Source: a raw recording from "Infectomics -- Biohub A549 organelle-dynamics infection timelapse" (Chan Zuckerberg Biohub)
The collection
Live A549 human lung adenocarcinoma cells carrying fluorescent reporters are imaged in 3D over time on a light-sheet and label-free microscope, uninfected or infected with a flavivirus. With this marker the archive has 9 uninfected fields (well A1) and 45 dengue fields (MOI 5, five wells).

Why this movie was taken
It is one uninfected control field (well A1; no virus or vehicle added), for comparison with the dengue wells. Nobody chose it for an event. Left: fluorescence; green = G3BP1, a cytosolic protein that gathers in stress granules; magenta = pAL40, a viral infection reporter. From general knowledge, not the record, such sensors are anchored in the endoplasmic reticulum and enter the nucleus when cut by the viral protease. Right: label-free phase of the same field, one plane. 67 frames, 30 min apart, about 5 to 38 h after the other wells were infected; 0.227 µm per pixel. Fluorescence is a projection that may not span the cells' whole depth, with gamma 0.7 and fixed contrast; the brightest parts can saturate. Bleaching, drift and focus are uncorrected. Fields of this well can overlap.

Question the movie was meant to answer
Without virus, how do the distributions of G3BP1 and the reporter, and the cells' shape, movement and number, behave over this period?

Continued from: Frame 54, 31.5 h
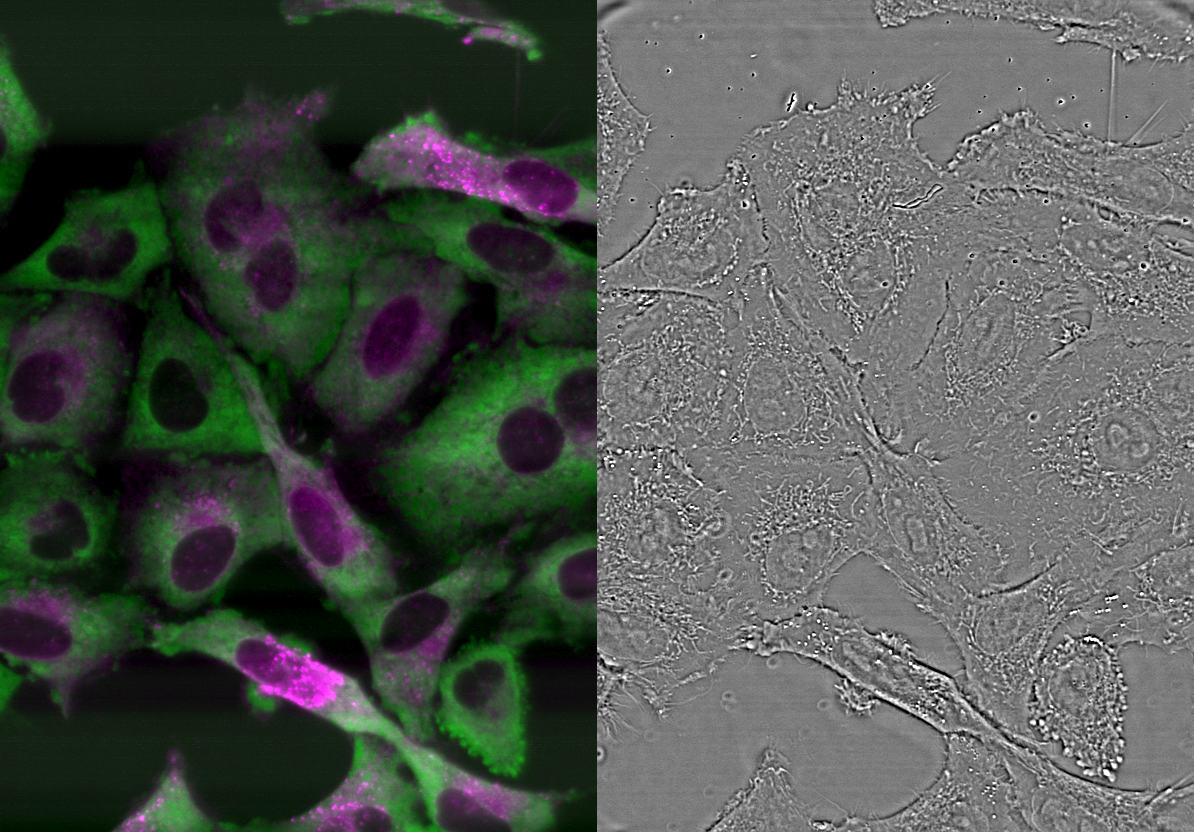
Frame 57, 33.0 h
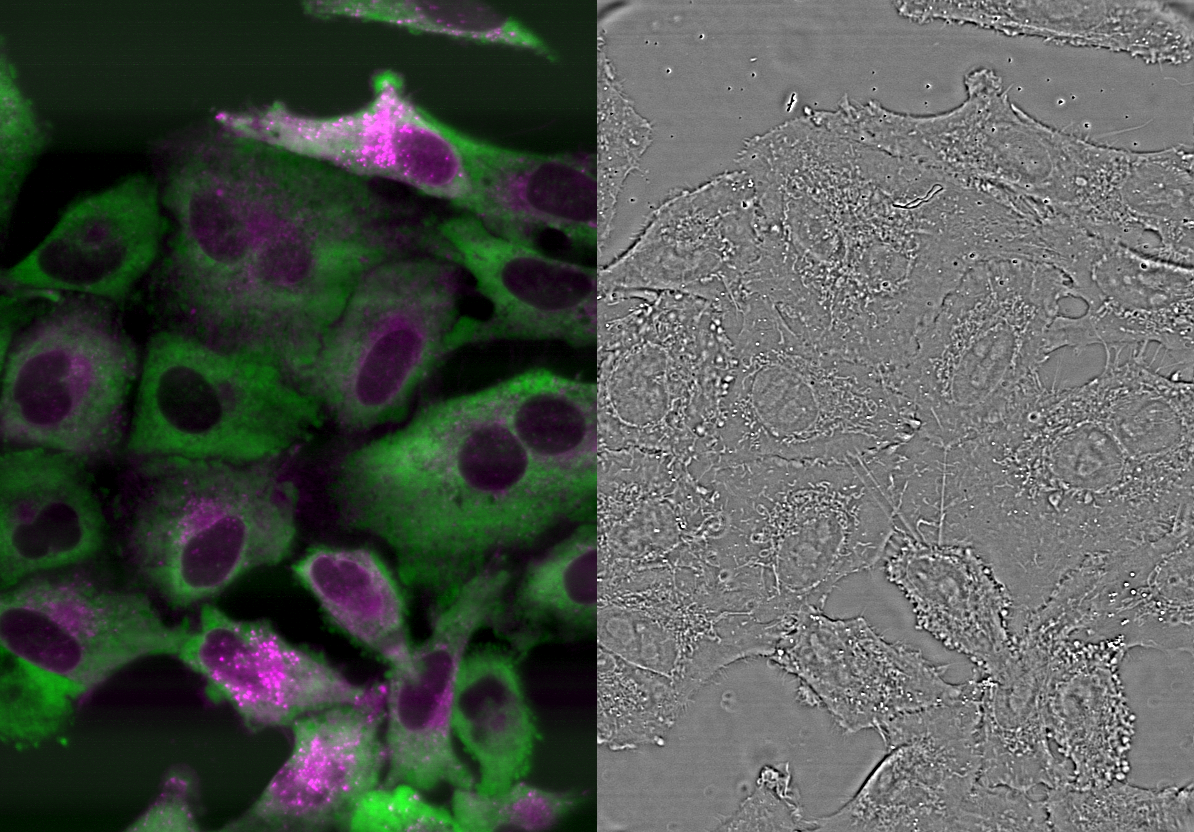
The inner cell has lost its place in the island. Its anchored process shortens through 32.0 h, lets go of the upper neighbours by 32.5 h, and is gone by 33.0 h, leaving a compact, blebby cell at the free margin. Fine strands fan back along its path, probably retraction fibres from adhesions that yielded to contraction. The G3BP1-rich neighbour spreads into the vacated space, while the exiting cell keeps its virus-free nuclear reporter.

The bridging cell below also draws in its tail, becoming broad and compact by 32.5 h, with pAL40 compartments gathered beside its nucleus. At the upper right, the puncta-rich cell advances along the free edge of the upper cell with two nuclear profiles, its compartments condensing toward the nucleus; clustering here accompanies shape change, not infection.

The binucleate cell shifts left and opens a gap along its upper edge by 33.0 h, still spanned by strands. G3BP1 forms no clear granules, and no division is visible.

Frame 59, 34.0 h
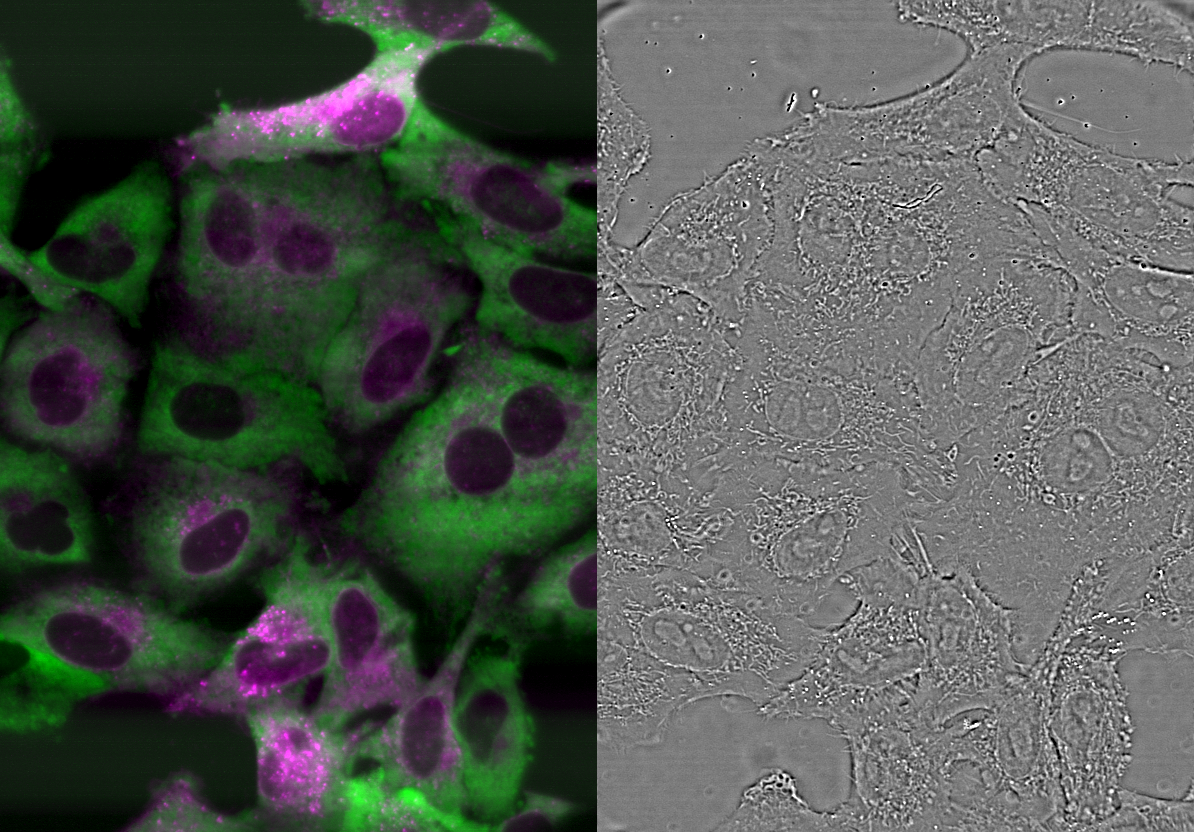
Cells that had lost contact are re-forming it, so the island is closing ranks at two margins. At the upper right, the puncta-rich cell turns its blebby knob into a thin process that reaches the cell at the top by 33.5 h. By 34.0 h this is a broad bridge with smooth, concave edges, probably under contractile tension, and the puncta-rich cell's nucleus has moved toward it. The earlier stretching between these two was therefore reversible.

At the lower margin, the expelled cell loses its blebs and respreads upward from 33.5 h. Its puncta-rich neighbour first extends a G3BP1-rich, ruffling lobe into the gap, and by 34.0 h the two abut. The neighbour's pAL40 compartments regroup mainly on that newly extended side as its nucleus elongates. The expelled cell keeps a nuclear haze, but its reporter is denser below the nucleus.

The binucleate cell also largely closes its upper gap. G3BP1 forms no clear granules; one bright sliver at that border is probably a membrane fold. No division is visible.

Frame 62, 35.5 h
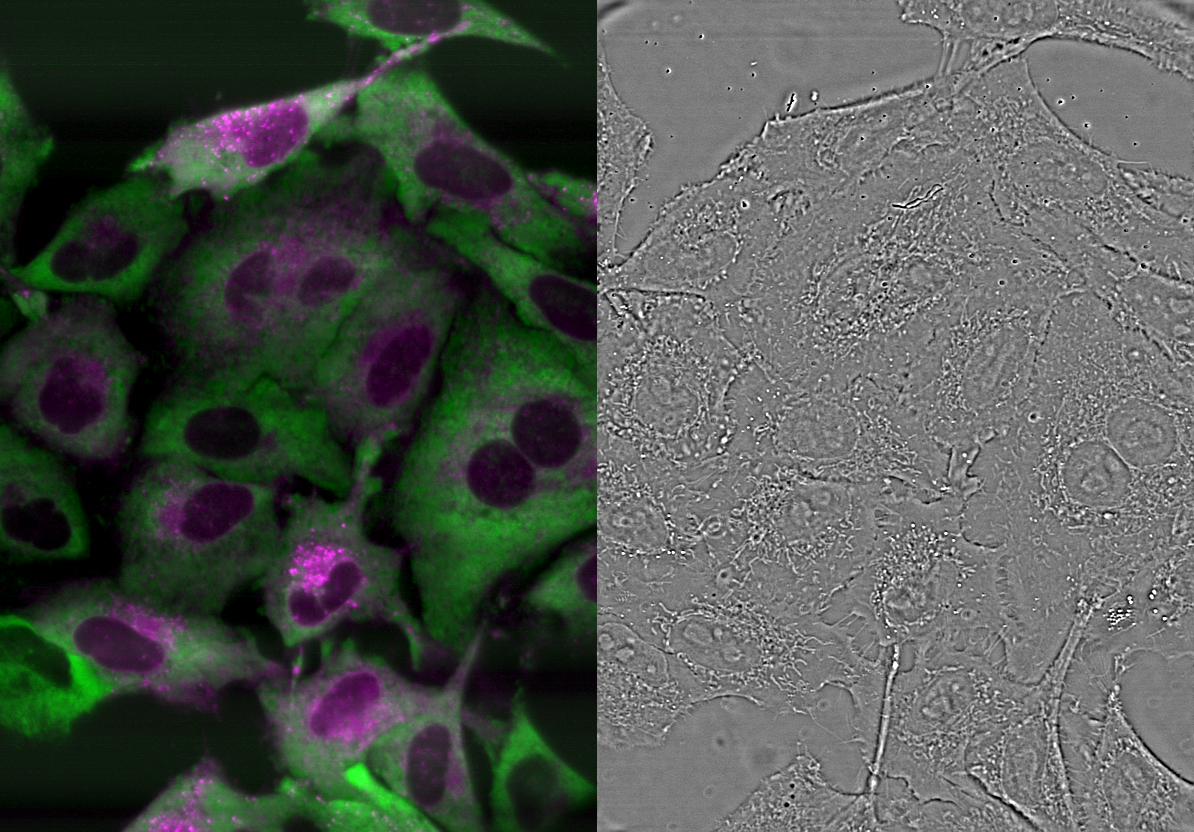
The puncta-rich cell and the expelled cell trade places, so the lower-margin contact formed at 34.0 h was brief. The puncta-rich cell pushes into the island from 34.5 h, its pAL40 compartments gathered ahead of its nucleus. By 35.5 h it is star-shaped, with a thin process reaching between upper neighbours and its nucleus folded into lobes, probably by compression and cytoskeletal forces. A straight, taut strand runs down from its rear, either its own tail or a tether left by the cell below, which draws away. The expelled cell slides outward and flattens, with reporter both over its nucleus and around it.

At the upper right, the re-formed bridge thins steadily to a puncta-carrying process as the cell's nucleus moves away, so "closing ranks" was too strong for that margin too. The upper cell's two nuclei shift inward and look indented. The earlier bright sliver is gone by 34.5 h. G3BP1 forms no clear granules, even under this deformation, and no division is visible.

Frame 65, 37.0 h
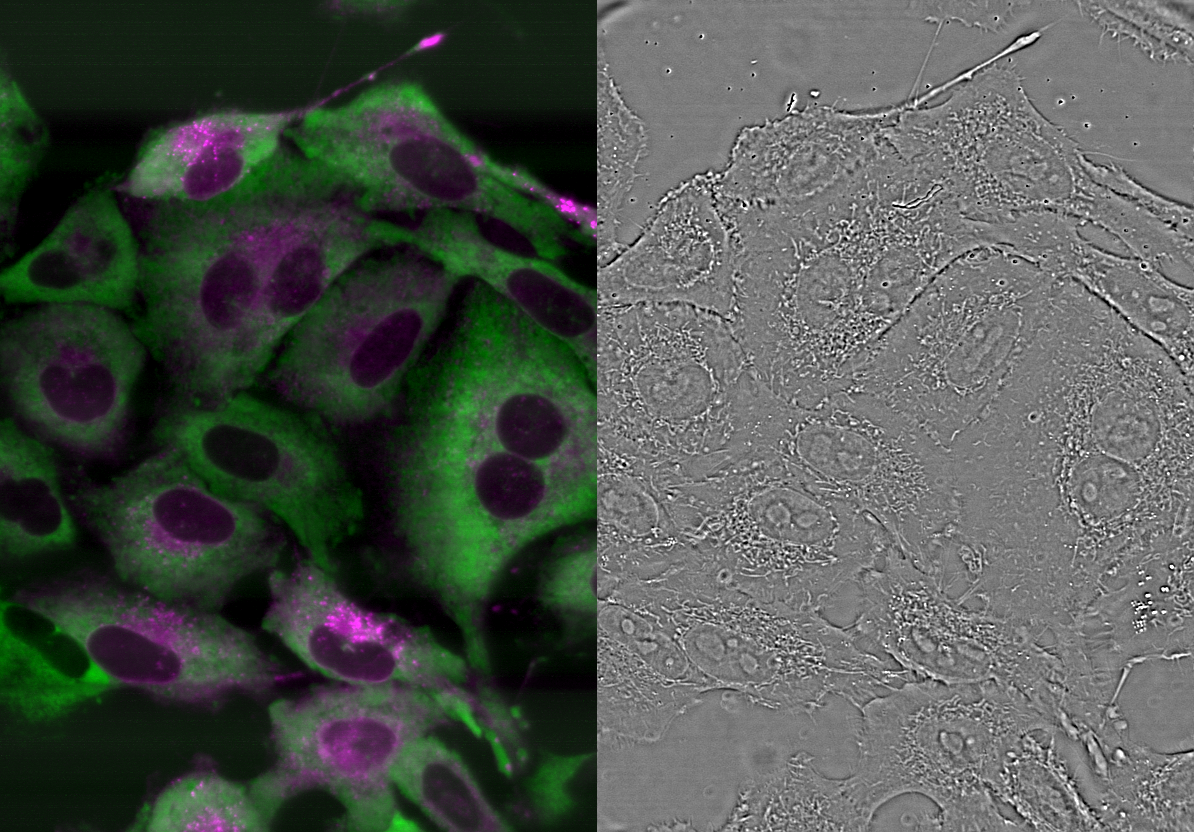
The puncta-rich cell fails to establish itself inside the island and repolarises toward the free margin. Its upper process thins through 36.5 h, still carrying pAL40 compartments, and is gone by 37.0 h, when the cell instead extends ruffling, G3BP1-rich processes outward. Its adhesions among the upper neighbours probably gave way to contraction. Meanwhile the folded nucleus smooths into a crescent around the compartments, so the lobes were reversible deformation. The taut strand behind it had vanished by 36.0 h.

At the upper right, the bridge breaks by 36.0 h and the top cell moves away. The other puncta-rich cell compacts but keeps a thin process ending in a reporter-rich bulb, about 5 µm long and 2 µm wide. From 36.0 to 37.0 h the bulb moves roughly 6 µm toward the cell body, so its outer attachment is probably yielding as the strand pulls, and membrane compartments may be trapped in it.

The binucleate cell's lower end narrows to a tail, its paired nuclei turn, and the upper two-nucleus cell's lower edge becomes a sharp arc, suggesting tension. Bright slivers in the new processes look like thick or folded protrusions; G3BP1 otherwise stays diffuse, and no division is visible.

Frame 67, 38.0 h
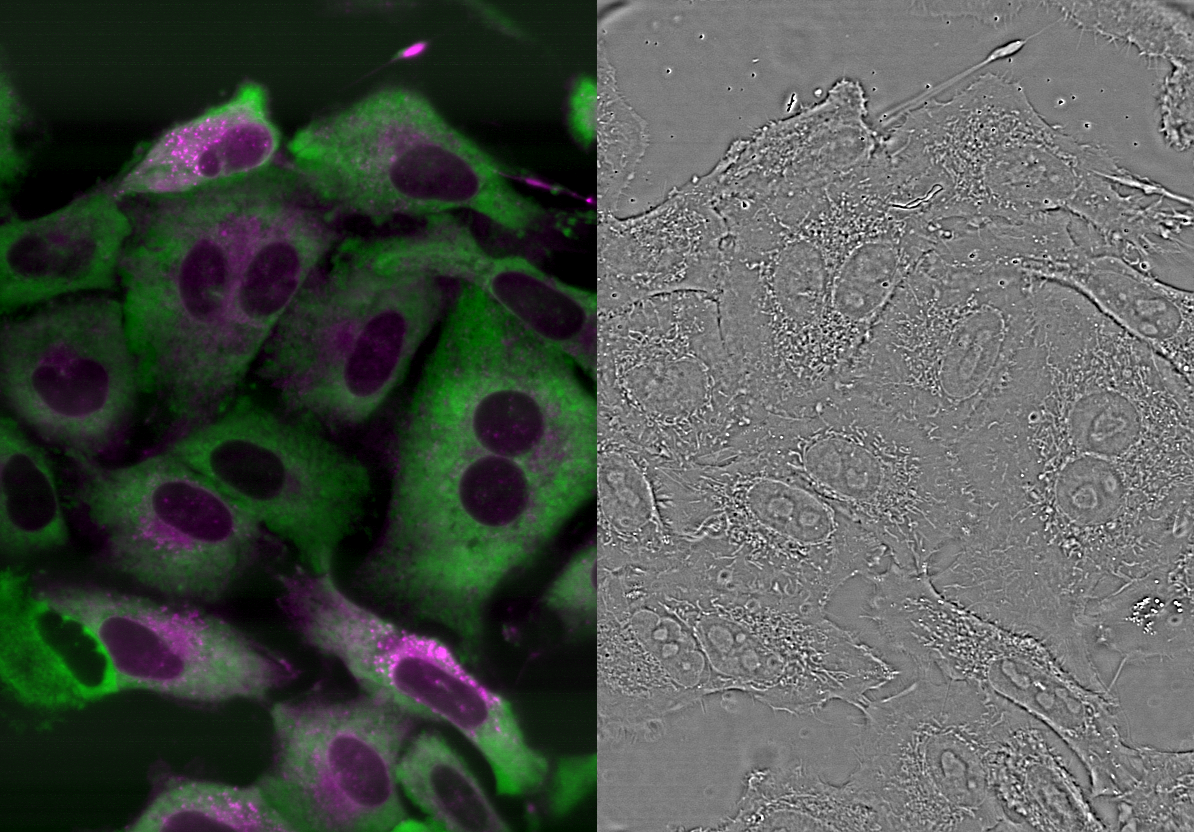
The puncta-rich cell at the upper margin loses the last visibly cytoplasmic link to its old process, but the tip stays tethered. The process is reduced to fine strands by 37.5 h, and the reporter-rich bulb at their end creeps another 4 to 5 µm toward the cell by 38.0 h. Tension in the strands probably drags it, so it may yet be recovered rather than shed. The cell blebs all along its free edge at 37.5 h, probably from a burst of contractility, then by 38.0 h concentrates protrusion in one G3BP1-rich knob. Its nucleus lies toward that side, with the pAL40 compartments behind. A small rounded profile beside the nucleus could be a lobe or a vacuole.

The lower puncta-rich cell completes its outward repolarisation, its crescent nucleus becoming oval behind a broad G3BP1-rich front. The binucleate cell retracts its lower tail. The expelled cell's nuclear haze weakens relative to a perinuclear patch, so overlying compartments probably contributed.

G3BP1 still forms no clear granules and no division is visible. Across these 33 h, uninfected cells divided, migrated and deformed without obvious stress granules, but carried a variable reporter background that dengue comparisons must allow for.

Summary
These A549 cells form a loose epithelial island that keeps proliferating and exchanging neighbours. G3BP1 stays dispersed in the cytosol, as expected while translation initiation runs normally, and enters the nuclear region only in mitosis, after envelope breakdown. Divisions were visible at about 6.0-6.5, 8.5-9.5, 14.5-15.0, 21.5-22.0 and 24.5-25.0 h, plus probable ones at both field edges near 6.5 h. Daughters usually respread within an hour or so and excluded G3BP1 again. No division was visible after 25.5 h.

Cells wedged between neighbours, reversed after contact (17-18.5 h) and entered or left the sheet (20-21 and 29-33 h), probably through contractility working against yielding adhesions. Deformed nuclei often recovered their shape. In the binucleate cell vacuoles came and went within about an hour, several times half an hour after a marginal ruffle, which fits macropinosomes. pAL40 puncta, probably in ER-derived, Golgi-region or lysosomal compartments, were inherited at division and regrouped as cells repolarised. By 38 h the island occupied much of the formerly open substrate.

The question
The movie answers it partly. G3BP1 is the clearest result: it was diffuse at 5.0, 16.0, 25.5, 31.5 and 38.0 h, with no obvious granules even during division or squeezing. One dengue field shown at the same contrast does develop bright G3BP1 granules, so granules of that kind would have been seen here. Small ones could be missed, and saturation hides detail in some lamellae.

The reporter was mainly perinuclear and punctate, but several nuclei carried a variable haze (5.0, 16.0, 31.5 h) that did not build up. By 32-38 h the median nuclear reporter was about 0.07 of full scale here and 0.34 in that dengue field, and a level passed by nearly all its nuclei was passed by about 3% of these. Haze that faint cannot indicate infection, but filled, bright nuclei can. Mock cells with a similar ER-anchored reporter likewise showed no nuclear increase (PMC9640912).

Cells remained motile and changed shape constantly, without visible death. Visible cell number rose from roughly ten to the high teens, but divisions, entries and exits are mixed, and most of the field shifted together by about 13 µm between 24.5 and 26.0 h, probably sample or stage movement. One field gives no rates, and bleaching and focus are uncorrected.

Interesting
1. The central binucleate cell never divided in 33 h, and neither did an upper neighbour with two nuclear profiles, while several single-nucleus cells did. Failed cytokinesis in A549 cells can stabilise p53 through the PIDDosome and restrain polyploidy (PMC5287111), although binucleate fibroblasts made by fusion enter S phase normally (PMC554097), so two nuclei alone need not arrest a cell. The persistence is clear, the arrest a guess from two cells; slow cycling would look the same. FUCCI imaging, EdU and p21 staining would test it.

2. Puncta dim in long-resident cells, whereas some arrivals are bright (16.0 h; upper right, from 29.5 h). In the binucleate cell, punctum brightness fell about five-fold by 18.5 h while its diffuse reporter hardly changed. Simple bleaching should dim both, unless new synthesis refills the diffuse pool; turnover or dispersal of the compartments is the alternative. The pattern is well supported in that cell, the cause uncertain. Imaging an unexposed field at the end, varying the light dose and pulse-labelling the reporter would separate these.

3. A retracting cell left a reporter-rich bulb, about 5 by 2 µm, on thin strands (36-38 h). Migrasomes form as swellings on retraction fibres and can reach several microns (PMC9950420), so it could be related. Yet it moved about 9 µm toward the cell in 2 h, so it was still tethered and pulled, and shedding was not seen. Tetraspanin-4 and integrin labelling, with membrane dye and electron microscopy, would identify it; following it longer would show whether it is recovered, released or taken up by neighbours.

